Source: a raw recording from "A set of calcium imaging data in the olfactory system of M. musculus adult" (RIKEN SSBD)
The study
Two-photon GCaMP imaging in living adult mice of sensory neurons, their axon terminals in olfactory bulb glomeruli, and mitral/tufted cells, comparing activity during nasal airflow and during odors at several dilutions.

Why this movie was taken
It is one trial of a concentration series with octylamine, 'Pna' (probably phenethylamine) and blanks. Here the label means octylamine 1:2700 (inferred). The mouse is tracheotomized, with artificial sniffing at one cycle per 0.6 s (inferred). GCaMP3 reports calcium in mitral/tufted cells, probably their dendrites in glomeruli; no structure is labelled in the frames. Both panels show the same 509 x 24 µm strip. Top: fluorescence in gray, fixed contrast, lightly smoothed. Bottom: dF/F against the mean of 48-53 s, 4 µm blur: black no change, red +30%, yellow +80%, white +150% or more, blue -25%, cyan -50%. The 207 frames, 0.106 s apart, each average 3 scans and cover 48.0-69.8 s of a 73 s recording. Odor times were not recorded; onset near 55 s is only an estimate from the series, and the offset is unknown. There is no breathing trace and no motion or bleaching correction, so shifts or drift can appear as colour.

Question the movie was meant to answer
Does calcium in this strip change around the odor at this dilution, and if so where, when and in which direction?

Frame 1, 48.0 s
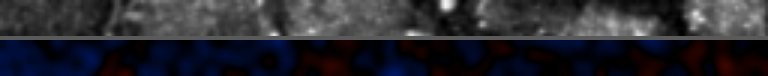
The strip probably crosses several glomeruli of the olfactory bulb, where mitral and tufted cells spread their apical dendritic tufts to meet sensory axons. GCaMP3 fills textured patches roughly 60-130 µm wide, about the size of mouse glomeruli. The dark gaps between them probably hold unlabelled juxtaglomerular cells or blood vessels, and the few compact bright spots could be labelled cell bodies or thick dendrites.

In the mouse, each glomerulus collects axons from sensory neurons expressing one odorant receptor. Their glutamate depolarizes the tufts and calcium enters, while local interneurons inhibit both axon terminals and tufts, so a glomerulus may be excited, suppressed or left unchanged. Airflow alone can also drive sensory neurons, so artificial sniffing may impose a rhythm before any odor. Octylamine at 1:2700 will test which glomeruli are recruited above that background, and in which direction.

For now the tufts sit near resting calcium. The dF/F map holds only weak, scattered deviations of both signs, and no patch rises or falls as a unit, apart from a slight deficit across the dimmest patch at one end. This frame belongs to its own baseline, so such deviations probably reflect noise, slight movement or sniff phase. Patch brightness also depends on GCaMP3 expression and focus, so brighter tufts are not necessarily more active.

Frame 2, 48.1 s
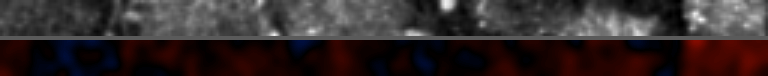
Mitral/tufted dendrites in the bright glomerulus-sized patch at one end of the strip probably took up calcium together. Within one frame, GCaMP3 there goes from mixed, near-zero deviations to about 8% above baseline, up to 14% in places. The rise fills the patch and stops at the dark gap beside it, as expected if tufts sharing one glomerulus receive common sensory input. Its fine structure brightens with little sideways displacement, so lateral drift is a poor explanation, but a small focus change could still contribute.

The other patches move the same way more weakly, by 2-5%, and the dim patch at the opposite end loses its deficit. Such a shared shift, well before the estimated odor onset, could be airflow-driven input arriving with an artificial sniff, strongest in the end glomerulus. A single frame cannot establish this: a sniff-locked response should return about every 0.6 s, or five to six frames.

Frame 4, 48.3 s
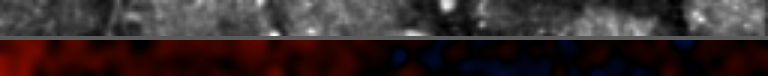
Mitral/tufted dendrites in the dim patch and the middle patch next to it took up calcium about 0.1 s after the bright end patch did. GCaMP3 in the dim patch climbs from baseline to about 9% above it within one frame and stays near 8% in the next; the adjacent middle patch reaches about 7% and then eases, and the one beyond it reaches about 4%. Meanwhile the bright end patch slips from about 8% to 2%, and the patches across the gap from it return to near zero. In other work, artificial sniffing drives many glomeruli to different degrees (PMC13116878), so staggered peaks in different glomeruli would be possible.

The quick fall of the end patch does not by itself speak against calcium: isolated GCaMP3 releases calcium with a half-time of about 0.13 s at body temperature (PMC4630588), and the swing is small. Slight movement in depth remains possible. Only a repeat at the 0.6 s sniff period could support airflow drive, though sniff-linked movement could repeat too. None of this bears on the odor yet.

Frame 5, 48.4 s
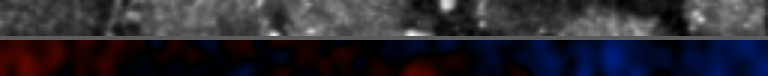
Calcium in the mitral/tufted dendrites of the bright end patch and its neighbour may be reaching the trough of a sniff cycle. GCaMP3 in both drops from near zero to about 6-7% below baseline in one frame, about 0.3 s after the end patch peaked, or half a sniff period. Because the baseline averages over many sniffs, a dip below it need not mean inhibition; it could simply be the interval between inputs.

The dim patch at the opposite end keeps more than half of its gain, while the middle patches fall back to mixed, near-zero values. That lag fits either staggered airflow drive or a tissue tilt. The deficit is weak in the dark gap between the two dipping patches, and their fine structure dims in place, which argues against sideways drift; a small movement in depth cannot be excluded from these frames. If this is sniff-locked, the bright end patch should rise again around 48.7 s.

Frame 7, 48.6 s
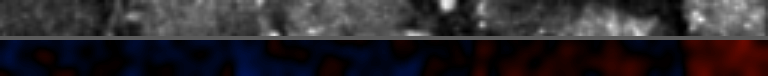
Mitral/tufted dendrites in the bright end patch have probably received a second pulse of airflow-driven input. GCaMP3 there stays below baseline for one more frame, then rises to about 7-8% above it, about 0.5 s after its first peak. That return is close to the 0.6 s sniff period and strengthens the sniff-locked reading, though one repeat is thin evidence. The rise is sharpest at the patch's edge, and the dark gap stays near baseline, as expected if tufts in one glomerulus share input. The patch across the gap recovers only to slightly above baseline.

The dim patch has meanwhile lost its gain, and the middle patches sit slightly low, so the two ends remain out of step. Staggered airflow input predicts that the dim patch will rise next, around 48.8-48.9 s. Structures hold their lateral position, but breath-linked movement in depth could repeat at this period too.

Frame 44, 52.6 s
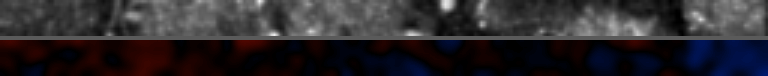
Mitral/tufted dendrites are still cycling around the same resting calcium four seconds later, with no patch settling higher or lower. The current gain of a few percent toward the dim end and the deficit of about 6% at the bright end are a phase of this cycle. Around this frame, the bright end patch reaches about 14% below baseline near 52.0 s, rises by 52.2-52.3 s and dips again by 52.6 s, close to the 0.6 s sniff period. GCaMP3 in the dim and middle patches follows 0.1-0.15 s later, peaking near 52.4 s.

Over the interval the rhythm swings about 7-8% either way in the bright end patch and its brighter neighbour across the gap, and about 3-5% elsewhere. The lag is not a smooth gradient: the dim patch and the middle patch beside it lag the bright end by 0.12-0.15 s, the next middle patch by about 0.11 s, and the patch across the gap by only 0.03-0.05 s, with nearly one value within each patch. Steps at patch borders and a rhythm that almost vanishes in the darkest gap fit glomeruli responding to airflow at different delays better than a tilting tissue, though movement in depth is not excluded. An odor response should stand out as a change lasting beyond this cycle; none has appeared.

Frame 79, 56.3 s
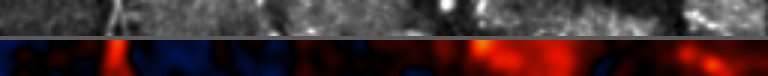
Octylamine has probably begun to drive selected mitral/tufted dendrites, because GCaMP3 now stays high through whole sniff cycles. From about 55.2-55.4 s, one glomerulus-sized territory beyond the bright cell-like spot rises to 15-33% above baseline on average, reaching about 65% along its edge near 55.8-55.9 s. It stays about 15-20% up even at the cycle's low phase, well beyond the earlier swing, with a sniff rhythm riding on top as each inhalation probably renews sensory glutamate. A no-odor trial from the same mouse shows no such rise here at this time.

The rise stops abruptly beside its brighter neighbour, which gains 11-18% only in the second sniff, so what I called one patch across the gap is probably two glomeruli.

Thin dendrite-like processes also respond: one in the bright end patch, about 30-45% up, and a forked one beside the dim patch, which climbs over two sniffs to about 35%. They were already faintly visible and keep their positions, so calcium entry explains them better than movement. The neuropil of the bright end patch joins in, holding 11-17% above baseline from 55.3 to 56.1 s before easing to about 5% by this frame. On the other side of the strip, the middle patch nearest the dim end instead stays about 5-8% low for some 0.7 s and misses a beat of its rhythm, and the dim patch dips less. That could be brief inhibition or a change in airflow as the odor line opens.

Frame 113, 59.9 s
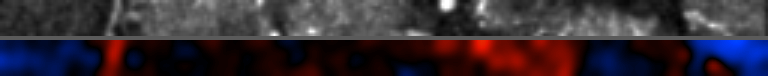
Octylamine now seems to have split the strip into excited and suppressed territories. The neuropil of the bright end patch crosses below baseline near 57.1 s and sinks to about 11-17% below it by 59.9 s, down to about 25% in places. Its sniff rhythm shrinks from about 7% to 2%, while the patch across the gap keeps cycling at full size. That fits sustained inhibition: juxtaglomerular interneurons, perhaps recruited by excited glomeruli, could reduce both sensory glutamate release and tuft depolarization, removing calcium that airflow normally maintains. Reduced sensory input would look the same. Loss of the rhythm in this patch alone makes focus drift a poor explanation, and in a no-odor trial from the same mouse it keeps both its level and its rhythm at this time. The thin process within the patch stays above baseline, pulsing between about 2 and 18%, so its cell probably receives different input.

The responsive glomerulus peaked near 56.5-56.6 s, averaging 37% above baseline and about 70% at its edges, and now swings between about 8 and 20%, with peaks and troughs sinking together, as adaptation or growing inhibition could produce. The forked process stays active at about 13-27%. The brighter neighbour gained up to 25% per sniff near 56.6 s and now swings by only a few percent about baseline. The middle patch nearer the bright cell-like spot pulses to 10-12% with each sniff, about twice its earlier rhythm, while the other cycles between baseline and about 10%. The dim patch sits only about 5% low.

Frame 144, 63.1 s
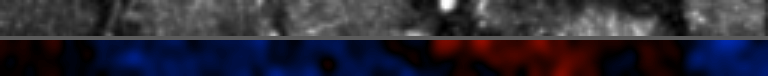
Octylamine probably stopped reaching the receptors around 61.3-61.8 s, because several territories changed together. The middle patch nearest the dim end produces one strong pulse of calcium at 61.3-61.6 s, averaging about 26% above baseline, more than twice its usual sniff pulse. The pulse fills the patch and stops at the next glumerular border, where the neighbouring middle patch is instead falling below baseline. It arrives on this patch's normal sniff beat, so it could be the first sniff free of odor-evoked inhibition, or an OFF response to the end of the odor; in other work, a few percent of glomerular regions respond at odor offset (PMC3578271).

The forked process and the thin one in the bright end patch lose their gain between 61.5 and 62.3 s, as expected if those cells stopped firing and cleared their calcium. The responsive glomerulus falls to near baseline between sniffs by 62.2 s, with pulses of only about 7% by 63.1 s. The bright end patch stays about 12% low on average, but its rhythm has returned, from 18% low to 5% low within a cycle, so inhibition there may be loosening. The dim patch swings to either side of baseline, peaking at 8%.

Both middle patches end about 4-10% below baseline, the one nearer the bright cell-like spot with almost no rhythm. They dropped within about a second, right after the pulse, which fits delayed inhibition or weakened drive better than bleaching or slow focus drift.

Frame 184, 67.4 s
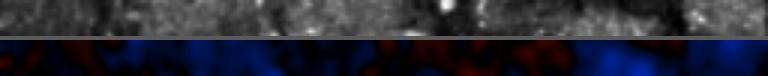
Octylamine's excitation is now essentially gone: mitral/tufted tufts in the responsive glomerulus still pulse to about 8% near 64.2 s but by 67 s cycle only about 3% to either side of baseline, as before the odor. Their calcium has probably been cleared, leaving mainly the sniff rhythm, and neither thin process shows renewed activity.

The brighter glomerulus beside it has instead moved from near baseline to about 3-17% below, and it stays low through the whole cycle from about 63.4 s. The end patch also remains low, swinging between about 2 and 16% below, and the middle patch nearest the dim end sits about 7-8% low. In a no-odor trial from the same mouse, the end patch and that middle patch end up about as low at this time, so their late deficits are probably not a response to octylamine; slow drift, bleaching or a change in airflow could produce them. The brighter glomerulus sinks further here than in that trial, so lasting interneuron inhibition or weakened drive remains possible for it.

The middle patch nearer the bright cell-like spot has partly recovered, from about 6% low to 1-4% low, while its neighbour stays low. Uniform bleaching alone therefore cannot explain the deficits. The end patch's early drop and lost rhythm remain better evidence of odor-evoked suppression than these late changes.

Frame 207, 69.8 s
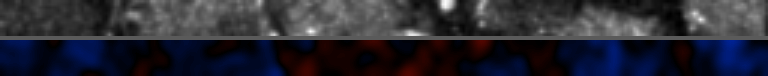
Mitral/tufted dendrites have returned mainly to the sniff rhythm. Tufts in the octylamine-responsive glomerulus now cycle within about 4% of baseline, so no odor-driven calcium remains there. The end patch still reaches about 14% below baseline near 69.4 s and comes back to 5% below by 69.7 s. Tufts toward the dim end reach their low 0.1-0.2 s later, the same order as before the odor, so the source of this rhythm outlasted the response; because the end patch lost its beat during the odor while its neighbour kept it, airflow drive is a better candidate than movement.

The brighter glomerulus comes to within 3-5% of baseline at its high phase, so its deficit is loosening. The middle patch nearer the bright cell-like spot is back at baseline, with peaks of about 3%, while its neighbour across the dark gap stays mostly low. Such uneven offsets could be lingering inhibition or slow drift.

Overall, this trial supports selective excitation from about 55.2 s, gone by 62-63 s, with a brief pulse in another patch near 61.4 s. Suppression of the end patch from 57 to 61 s is probable, since a no-odor trial from the same mouse lacks it, but that trial shares the late deficit, so the incomplete recovery says little about octylamine. Repeats would be needed to firm this up.

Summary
Mitral/tufted tufts read sensory axon input within glomeruli, while local interneurons can suppress both. From 48.0 to about 55 s, GCaMP3 cycled around rest every 0.60 s, by 7-8% either way in the bright end patch and its brighter neighbour and 3-5% elsewhere (percentages probably understate the true change, since the detector offset was left in). The dim end lagged the bright end by 0.12-0.15 s, in steps from patch to patch.

At about 55.2-55.4 s, the tufts of one glomerulus took up calcium within two or three frames. The kymograph, a line near this territory's edge, shows calcium held above baseline with a sniff-period ripple, peaking near 56.5-56.6 s at about 50% along the line and 70% at its brightest. The rise weakened sharply at a brighter neighbouring glomerulus, which gained only in pulses, while two thin processes elsewhere also responded. The bright end patch first rose by 11-17% for about a second, then crossed below baseline near 57.1 s and sank to 11-17% below, losing most of its sniff rhythm, probably through interneuron inhibition.

Excitation declined gradually. At 61.3-61.6 s a middle patch gave one strong pulse, about 26%, just as the processes switched off and the other middle patch fell, probably marking odor offset. Excitation was gone by 62-63 s, leaving the rhythm. Several patches stayed 5-15% low. In a no-odor trial from the same mouse the end patch and one middle patch end similarly low, so these late deficits are probably not specific to octylamine.

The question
Yes, with one main response of each sign. Calcium rises in one glomerulus-sized territory and two thin processes from about 55.2 s, peaks near 56.6 s and is gone by 62-63 s; the no-odor trial lacks this rise, reaching only about 4% on average in that territory, and octylamine 1:300 repeats it. Abrupt onset, confinement and stable structure make drift or movement a poor explanation. A decrease in the bright end patch from 57 to 61 s is probable: octylamine 1:300 repeats it, and the no-odor trial shows neither the early drop nor the lost rhythm. One middle patch and the bright cell-like spot are also active in the no-odor trial at 56-62 s, so their gains cannot be credited to octylamine. Onset matches the estimated odor time, but it was not recorded; offset near 61.5 s is inferred from the signals, and each condition was checked in one trial.

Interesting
1. The middle patch nearest the dim end pulses strongly at 61.4 s, when the odor probably ends. The same patch is strongly active throughout 56-62 s in the no-odor trial, and pulses near 61.5 s in two 'Pna' trials and weakly at octylamine 1:300. One reading is that it responds to the carrier flow or its contents, that odors suppress it, and that it is released briefly when the odor leaves first. An OFF response is the alternative. The pulse is certain, its cause is not. Recording valve and flow timing, varying odor duration and blocking GABA receptors locally would help.

2. A thin process in the bright end patch still pulses above baseline at 59.9 s while the surrounding tufts are suppressed. In the 'Pna' 1:8100 trial it responds without suppression of the patch, so it probably has different input; it could be a mitral or tufted cell's dendrite or one passing through. Confidence is moderate. Tracing it to its soma and repeating the trials would test this.

3. The sniff rhythm is probably neural. Its lag changes in steps at patch borders, it nearly vanishes in the darkest gap, no sideways motion accompanies it, and during octylamine it fades from about 7% to 2% in the end patch while the patch across the gap keeps it. Movement in depth could still add to it. A calcium-insensitive red reference, a breathing trace and pausing the artificial sniff would settle this.

